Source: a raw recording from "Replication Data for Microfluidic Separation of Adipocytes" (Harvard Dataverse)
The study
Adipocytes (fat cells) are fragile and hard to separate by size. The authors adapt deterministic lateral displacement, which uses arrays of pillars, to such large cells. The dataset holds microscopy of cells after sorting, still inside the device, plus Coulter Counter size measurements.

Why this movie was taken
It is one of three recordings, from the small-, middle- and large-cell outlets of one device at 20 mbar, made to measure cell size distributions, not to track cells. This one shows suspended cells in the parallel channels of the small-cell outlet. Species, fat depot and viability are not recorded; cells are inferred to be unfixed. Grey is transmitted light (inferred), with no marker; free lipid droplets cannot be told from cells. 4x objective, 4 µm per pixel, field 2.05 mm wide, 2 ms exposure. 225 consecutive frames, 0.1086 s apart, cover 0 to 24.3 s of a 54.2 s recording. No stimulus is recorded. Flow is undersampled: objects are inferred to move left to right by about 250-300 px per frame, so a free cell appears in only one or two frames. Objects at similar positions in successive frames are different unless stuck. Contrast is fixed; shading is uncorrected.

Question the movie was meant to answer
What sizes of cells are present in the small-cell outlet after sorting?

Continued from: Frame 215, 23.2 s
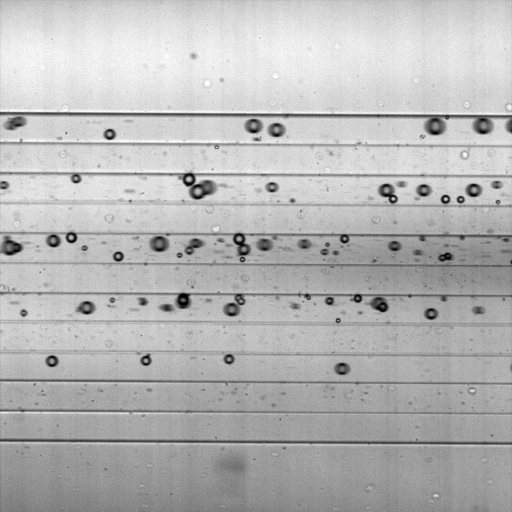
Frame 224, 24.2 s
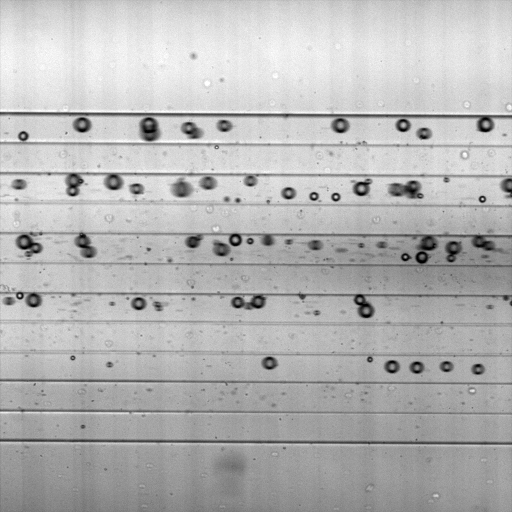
The outlet's adipocytes can overtake as a group. In the fifth lane, four cells of about 50-60 µm trailed a ring of about 20 µm, and one frame later all four lie ahead of it. They probably advanced 1.17-1.24 mm while the ring covered about 0.44 mm. Their gaps shifted and the train lengthened slightly, so they were travelling in similar flow layers rather than bound together. The fifth lane can thus carry several fairly large cells at once, but the bias between lanes stands: since 22.7 s about half the single bodies in the first lane reached 60 µm, against 6% in the fifth.

In the second lane, two rings of about 35 µm toward the lower wall probably covered 0.65-0.67 mm each, again keeping close without touching.

Numbers still swing: the first lane filled, thinned, clustered densely, and now holds about ten cells. The sixth lane was not lastingly empty, as small bodies returned, one of them now about 15-20 µm. A touching pair in the fourth cannot be matched securely, so adhesion stays open there. Sizes still span about 15-70 µm, and nothing has lodged.

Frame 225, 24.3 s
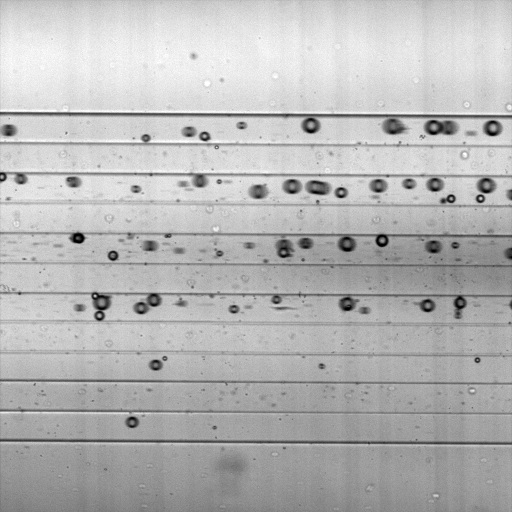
Fast adipocytes have cleared the fifth lane, leaving the slow small bodies behind. All five of its larger cells, including the four that overtook a 20 µm ring, have left. That ring advanced about 0.43 mm, matching its previous step, so being passed did not measurably slow it. Two other small bodies probably covered about 0.37 and 0.85 mm, and one now sits beside a newly arrived cell of about 45 µm. It travelled alone a frame ago, so this "attachment" is an encounter. The same three small bodies thus appear in both frames while every large cell is replaced, the counting bias in its plainest form.

The second lane carries an elongated body about 100 by 60 µm. Motion blur alone would add only about 20-25 µm, so overlapping cells, a joined pair or a deformed cell are likelier. A first-lane body bears a ragged leading projection, perhaps matrix or damage. The sixth lane has regained a cell near 50 µm; nothing has lodged.

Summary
Suspended adipocytes, probably each a large lipid droplet in a thin rim of cytoplasm, are carried through six lanes of the small-cell outlet after pillar sorting. Free oil droplets would look the same. Bodies of about 15-70 µm passed throughout, from 0.0 to 24.3 s. The number in view rose steadily from about 34 to about 60 per frame while sizes stayed the same. Counts in each lane swung quickly, mostly no more than randomly spaced arrivals would. A size bias between lanes, apparent by 9.1 s, persisted: about 48% of single bodies in the first lane measured at least 60 µm, 27% in the second and 7-14% in the others. Within the second to fourth lanes, most large cells rode in the half nearer the first lane.

From 20.1 s, matching consecutive frames showed cells shearing apart. Some covered up to about 1.57 mm per frame, while tiny wall-side rings covered about 0.14-0.24 mm. Many apparent attachments proved to be overtaking: at 24.2-24.3 s, large fifth-lane cells passed a 20 µm ring and left while it crept on. Debris and ragged bodies also passed. I saw no cell lodge or rupture.

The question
The movie answers partly. Across the flow, single round bodies of 20 µm or more had a median near 48 µm, half between about 32 and 56 µm; smaller ones also passed. Fewer than 3% reached 72 µm, many of those overlaps; rare clean single cells reached about 75-80 µm. Measured the same way, companion recordings of the middle and large outlets gave medians near 68 and 80 µm, with about 40% and 94% at or above 72 µm. The device therefore did separate by size, with overlap.

A true distribution does not follow. Slow wall-side rings recur across frames while fast, mostly large cells appear once or not at all, so per-frame counts favour small bodies. Blur, focus, dark rims and overlap affect diameters, and oil droplets may be included (a known bias, PMC6224185). Without the input, recovery and purity cannot be judged.

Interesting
1. Adipocytes passed one another without measurable slowing, such as a 35 µm ring at 22.8-23.0 s and a 20 µm ring at 24.2-24.3 s. This suggests little adhesion for those pairs, with wall distance and depth setting speed. Irregular bodies were still about 4-13 percentage points commoner than chance overlap predicts, so some clumps or ragged pieces are probably real. High-speed imaging with membrane dye would test it.

2. Fibres and ragged bodies reached this outlet, including a fan of strands at 6.2 s, a dark mass about 150 µm long at 20.6 s and slivers at 22.6 s. They could be undigested matrix, clumps or broken cells, and slender pieces may be sorted by their short axis (PMC4213443). Collagen, lipid, nuclear and viability stains would help.

3. The outlet's load nearly doubled in 24 s without a change in sizes or clear change in blur, so cells probably became more concentrated rather than slower. Buoyant cells collecting near the inlet is one guess. The rise is clear, the cause unknown. Imaging the inlet and all outlets together would test it.

